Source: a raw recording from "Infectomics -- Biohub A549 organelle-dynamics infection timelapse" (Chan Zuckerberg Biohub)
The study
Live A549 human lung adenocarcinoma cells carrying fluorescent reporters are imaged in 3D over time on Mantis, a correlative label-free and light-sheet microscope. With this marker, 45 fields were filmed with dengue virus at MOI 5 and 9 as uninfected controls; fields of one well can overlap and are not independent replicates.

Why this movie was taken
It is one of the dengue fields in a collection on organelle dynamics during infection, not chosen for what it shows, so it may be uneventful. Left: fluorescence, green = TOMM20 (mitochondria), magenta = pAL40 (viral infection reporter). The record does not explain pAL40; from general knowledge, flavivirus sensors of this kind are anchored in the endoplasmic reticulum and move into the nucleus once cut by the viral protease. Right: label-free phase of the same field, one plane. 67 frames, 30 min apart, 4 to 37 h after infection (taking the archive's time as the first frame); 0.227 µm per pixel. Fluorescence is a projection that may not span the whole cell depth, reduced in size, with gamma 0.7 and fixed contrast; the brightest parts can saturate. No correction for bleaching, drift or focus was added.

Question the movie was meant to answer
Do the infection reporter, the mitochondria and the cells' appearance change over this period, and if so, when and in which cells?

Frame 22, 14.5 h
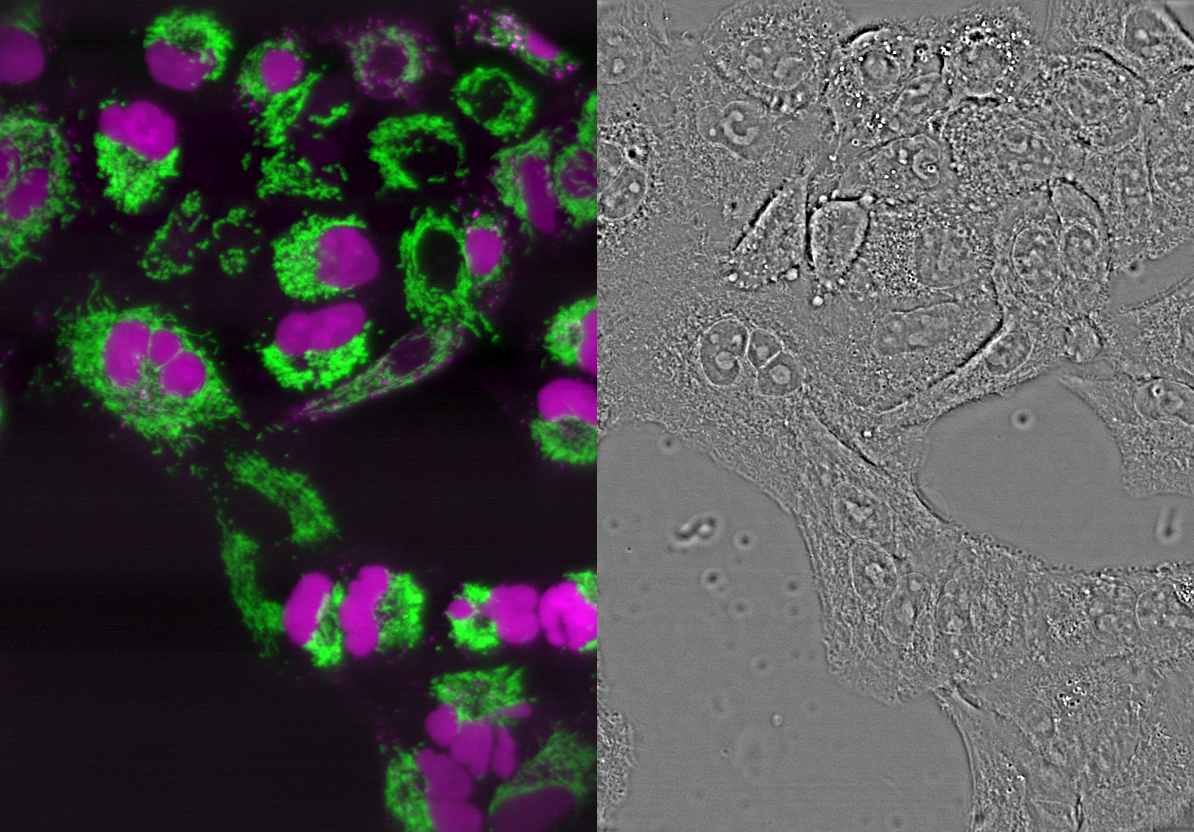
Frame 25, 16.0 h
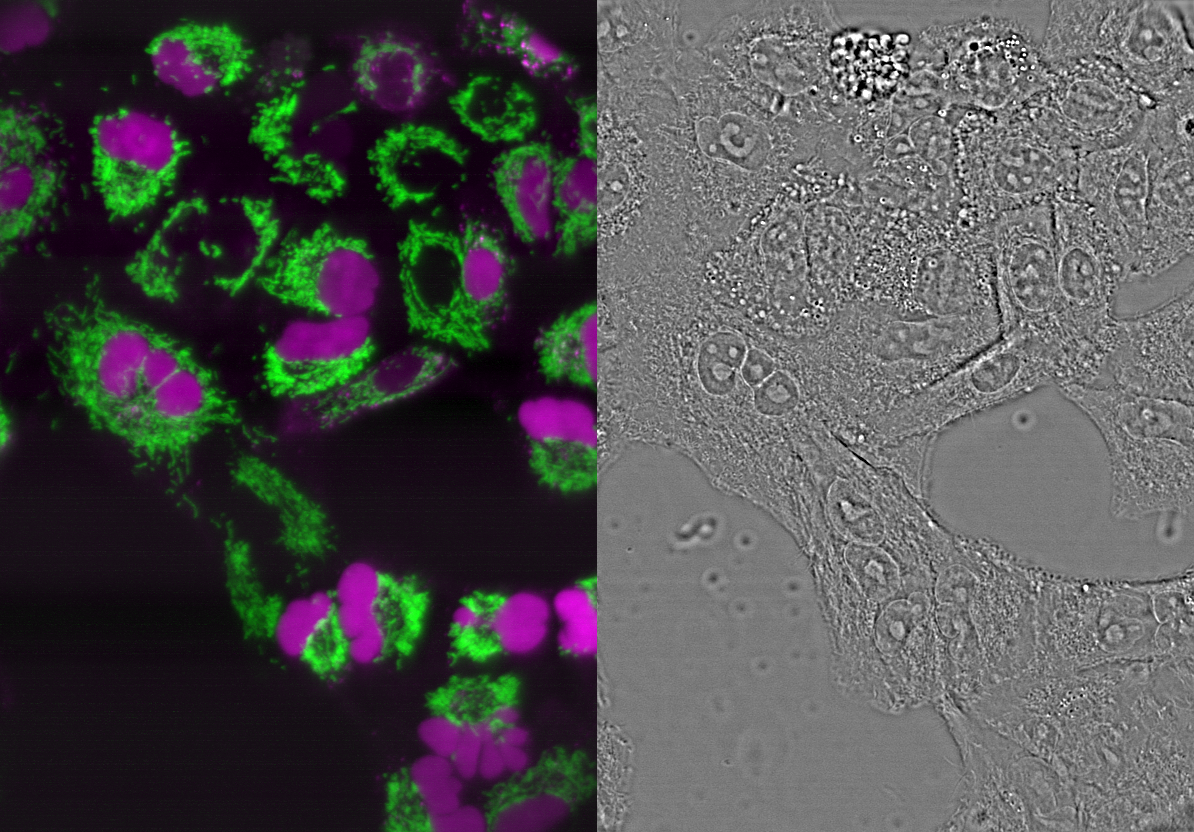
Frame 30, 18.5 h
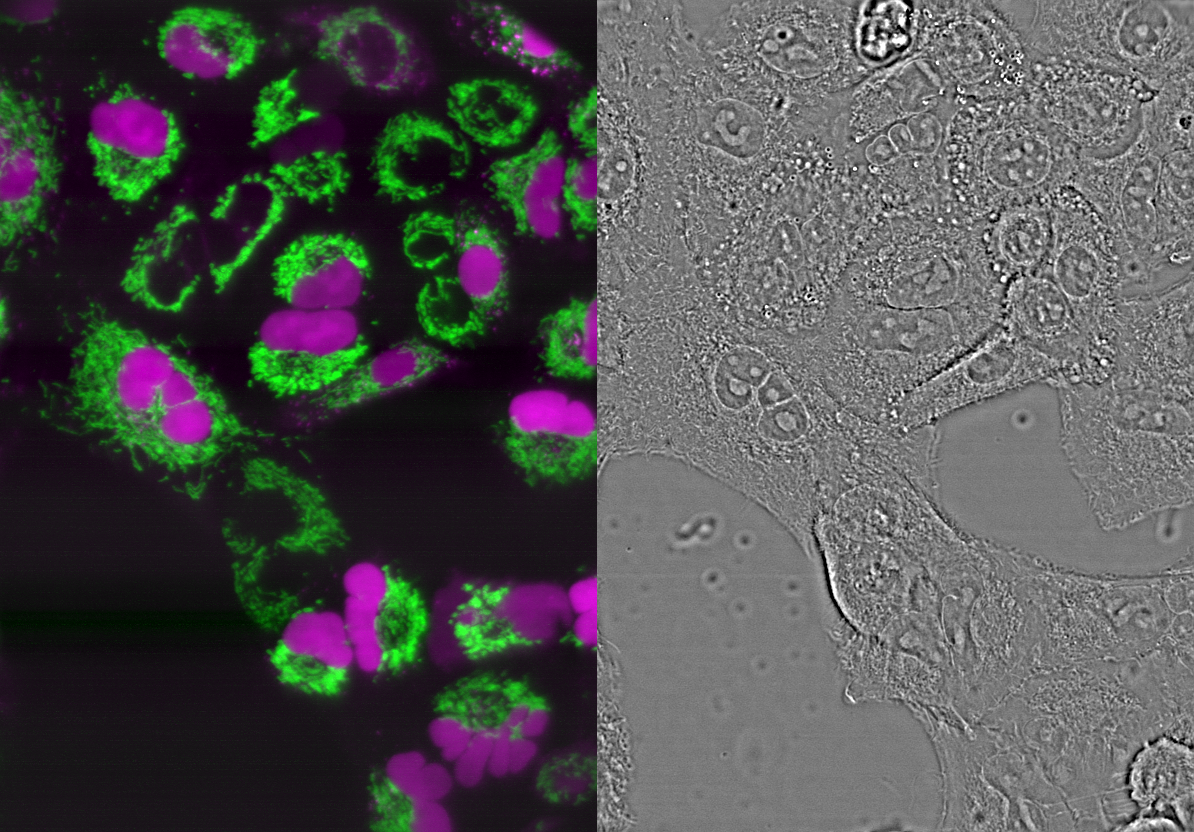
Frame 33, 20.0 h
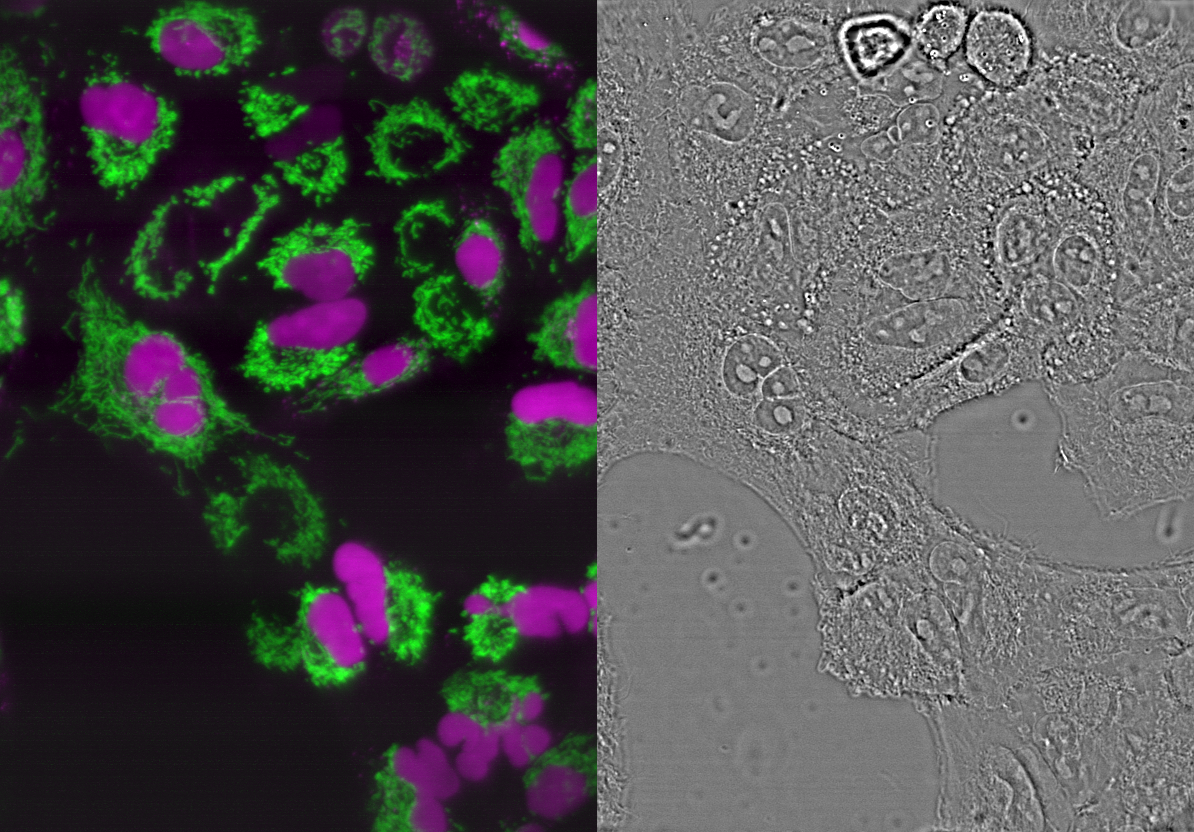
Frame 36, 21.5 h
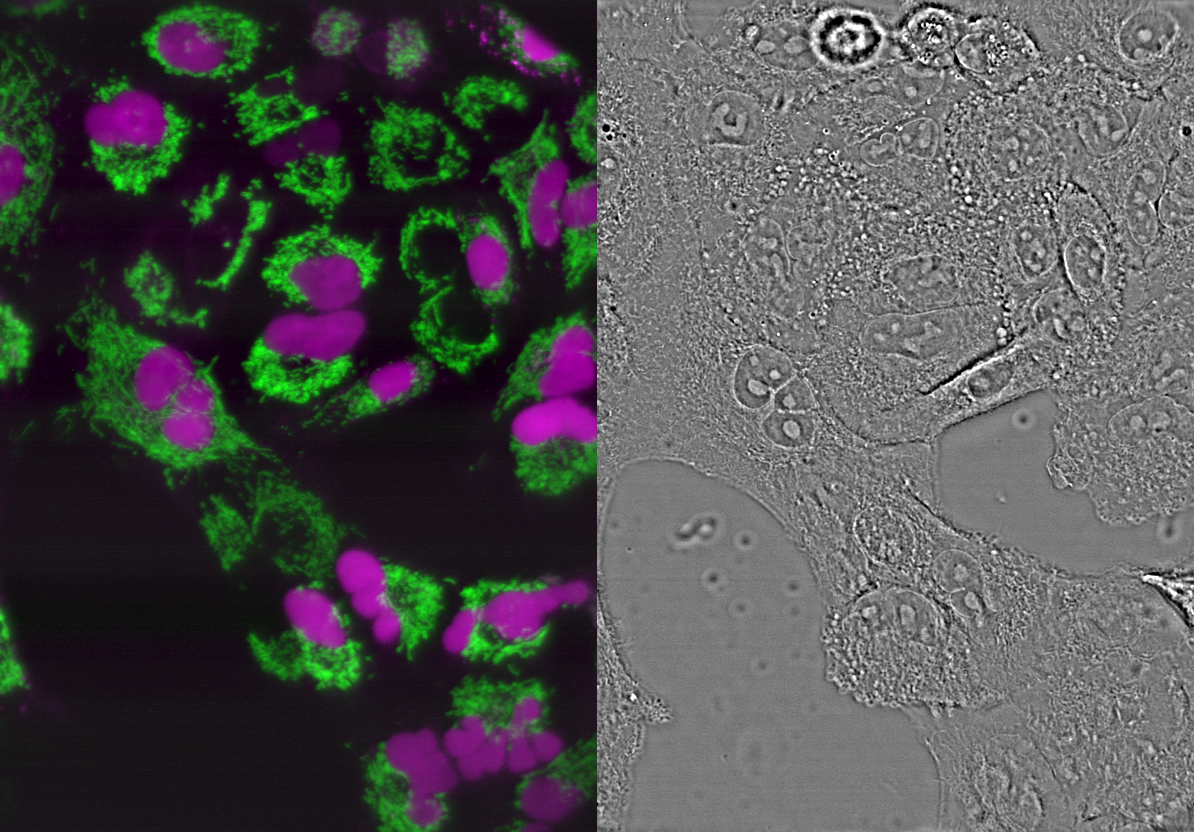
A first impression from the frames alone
Nuclear reporter escapes into a flat cell and returns within 30 min, probably envelope rupture and resealing. Seen: a bright nuclear pAL40 compartment becomes a cytoplasmic haze at 18.5 h and is nuclear again at 19.0 h, without rounding and with TOMM20 networks kept. A thin-necked nuclear lobe was already present. Established: strongly curved or lamin-poor sites can rupture and be resealed by ESCRT-III, after which an import-competent reporter returns. Inference: if frequent in infected cells, ruptures would expose DNA to cytoplasmic cGAS and would also corrupt any single-frame reading of the protease sensor.

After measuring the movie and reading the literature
A lobed nucleus leaks twice and refills
In two dengue-infected cells with oddly lobed nuclei, a fluorescent protein held in the nucleus twice spilled through the flat cell and was mostly back within 30 to 60 minutes, which probably means the nuclear wall tore and resealed, though no tear was seen directly and a link to the virus was not tested.

What could not be tested comes first: no envelope, lamin, DNA or cGAS marker exists here, the data are projections every 30 minutes, and uninfected cells keep this reporter outside the nucleus. A hole in the envelope and a role for dengue are therefore inferred or untested.

What is seen is a reversible spill. In the flagged cell the nuclear body fell between 18.0 and 18.5 h from 516 to 302 units and its attached lobe from 470 to 241, while the cytoplasm rose from about 40 to about 140; 30 minutes later body and lobe were back to 91-92%. Whole-cell signal changed by -3%, then +10%, with a border error of that order. The haze stopped at the cell's outline and the cell stayed flat with a visible nucleus. The reader missed that this cell had already leaked at 16.5 h, losing 20% and recovering. A thin-necked lobe preceded both.

Some measurements do not help. The nucleus stayed brighter than the cytoplasm at the peak, mitochondria looked blobby in that frame, TOMM20 fell 8%, and the touching right nucleus dimmed steadily at the image edge. Left and lower neighbours held their level. Projection can distort the nucleus-to-cytoplasm ratio and hide the neck, but it does not readily move signal from a nucleus into one cell's cytoplasm and back. Time averaging is not involved as far as the record says.

Four other dengue fields were searched from frame 10. Most hits were mitoses. One well, A4, held a cell with a branched nucleus that spilled at frames 29-30 and again at 43 without dividing between. So there are four clear events in two cells, in two of five dengue fields. Two weaker dips, A4 frame 39 and main frame 16, are less certain. Both clear cells have lobed nuclei by eye, but this was noticed afterwards and has no clean denominator.

Rupture and resealing is the best reading (about 80%). A short import failure without a hole is the main rival (about 13%); dengue protease is reported to cleave nucleoporins, though lasting pore damage would not reverse so fast.

The kind of event is known: blebs that form after mitosis and rupture repeatedly have been filmed with NLS-GFP in uninfected cells (PMC13761373). What remains new is only its occurrence in dengue-infected A549 cells with a protease-released reporter; I found no such report in limited searching. In these two cells the leak lowered the sensor's nuclear reading for one or two frames. Uninfected cells with a constitutive NLS reporter, imaged every few minutes with BAF or cGAS, would test both the hole and the virus.

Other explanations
1. Brief loss of nuclear import without a hole (Ran or energy stress, pore damage): about 13%. It also spills and refills, and the altered mitochondria at f30 fit it. Against it: abrupt, repeated in the same 2 cells. Lasting nucleoporin cleavage, as reported for dengue NS2B3 (PMC7354628), would not recover in 30 min.
2. Mitosis: rejected for the 2 clear cells. Mitoses found by the same detectors lose the nucleus entirely and give two daughters in 1-2 frames; these cells keep one lobed nucleus.
3. Focus, overlap, exposure or projection artefact: about 3%. Left and lower neighbours hold their level, the spill follows one cell's outline, and the total is kept within about 10%. The touching right nucleus does fall, but without recovery and while shrinking at the image edge.
4. Burst of newly cleaved reporter, or an ER pulse: about 2%. It predicts cytoplasmic gain without nuclear loss; the nucleus lost 20-41%.
5. Fusion with or transfer from a neighbour: about 2%. The spill is confined and reverses.
6. Within the rupture reading, ordinary rupture of deformed A549 nuclei unrelated to virus is at least as likely as a virus-promoted one.

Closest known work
Nearest, opened: PMC13761373 (searched passages). NLS-GFP time-lapse; blebs mostly form before rupture, typically within 12 h of mitotic exit, and give several ruptures per bleb (WT 2.2). Same: a lobe precedes two leaks in cell A, about 11-13 h after a division at about 5.5 h (judged from the overview, not tracked). Differs: no infection; wild-type, VPA-treated and Lmnb1-/- cells. Left as new: only that the same kind of event is seen in dengue-infected A549 cells with a protease-released reporter.
Others:
- PMC12669966 (opened): NLS-GFP at 2 min, then lamin, emerin and cGAS staining of bleb ruptures. No virus in the passages read.
- PMC8657813 (abstract only): interphase ruptures at weakened lamina, sealed by ESCRT and BROX. Mechanism only.
- PMC8928808 (abstract only): curvature dilutes lamin B and favours rupture; no virus.
- PMC7354628 (opened): fixed cells; dengue and Zika alter the envelope and cleave nucleoporins; cites NS3-lamin association and kidney-shaped nuclei with Zika. No live reversible leak in the passages read.
- PMC13392929 (opened): review of NS3 substrates; covers nucleoporins, no lamin passage returned.
- PMC9640912 (opened): the sensor class; no leak in the searched passages.
- PMC5472572 (abstract only): dengue activates cGAS through mitochondrial DNA; a different DNA source.

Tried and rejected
- First detector gave 165 candidates in the main movie, mostly motion; replaced by plateau-plus-nuclear-dip detectors, which recover both f26 and f30.
- Most remaining hits were mitosis, nuclear motion, background banding or early ER-reporter changes.
- Lobed shape as a risk factor: not established. Lobing was judged by eye after finding the events. Solidity below 0.9 occurs in 24-39% of nuclear segments in infected movies, but touching nuclei merge; the event segments gave 0.71-0.81 (A4 f40-42, merged with a neighbour), 0.82 (A4 f38) and 0.90 (main f15, merged). Cell A and the A4 f29 event have no solidity value.
- A4 nuclear core 453, 219, 507 (f42-f44): the segment at f40-42 includes a touching nucleus, so its absolute values are unreliable.
- Infected/uninfected rate comparison abandoned: control reporter stays outside nuclei; the 189 control segments in a check are not nuclei.
- No injection test was run; the miss rate is unknown. Total signal was not measured for the A4 events.

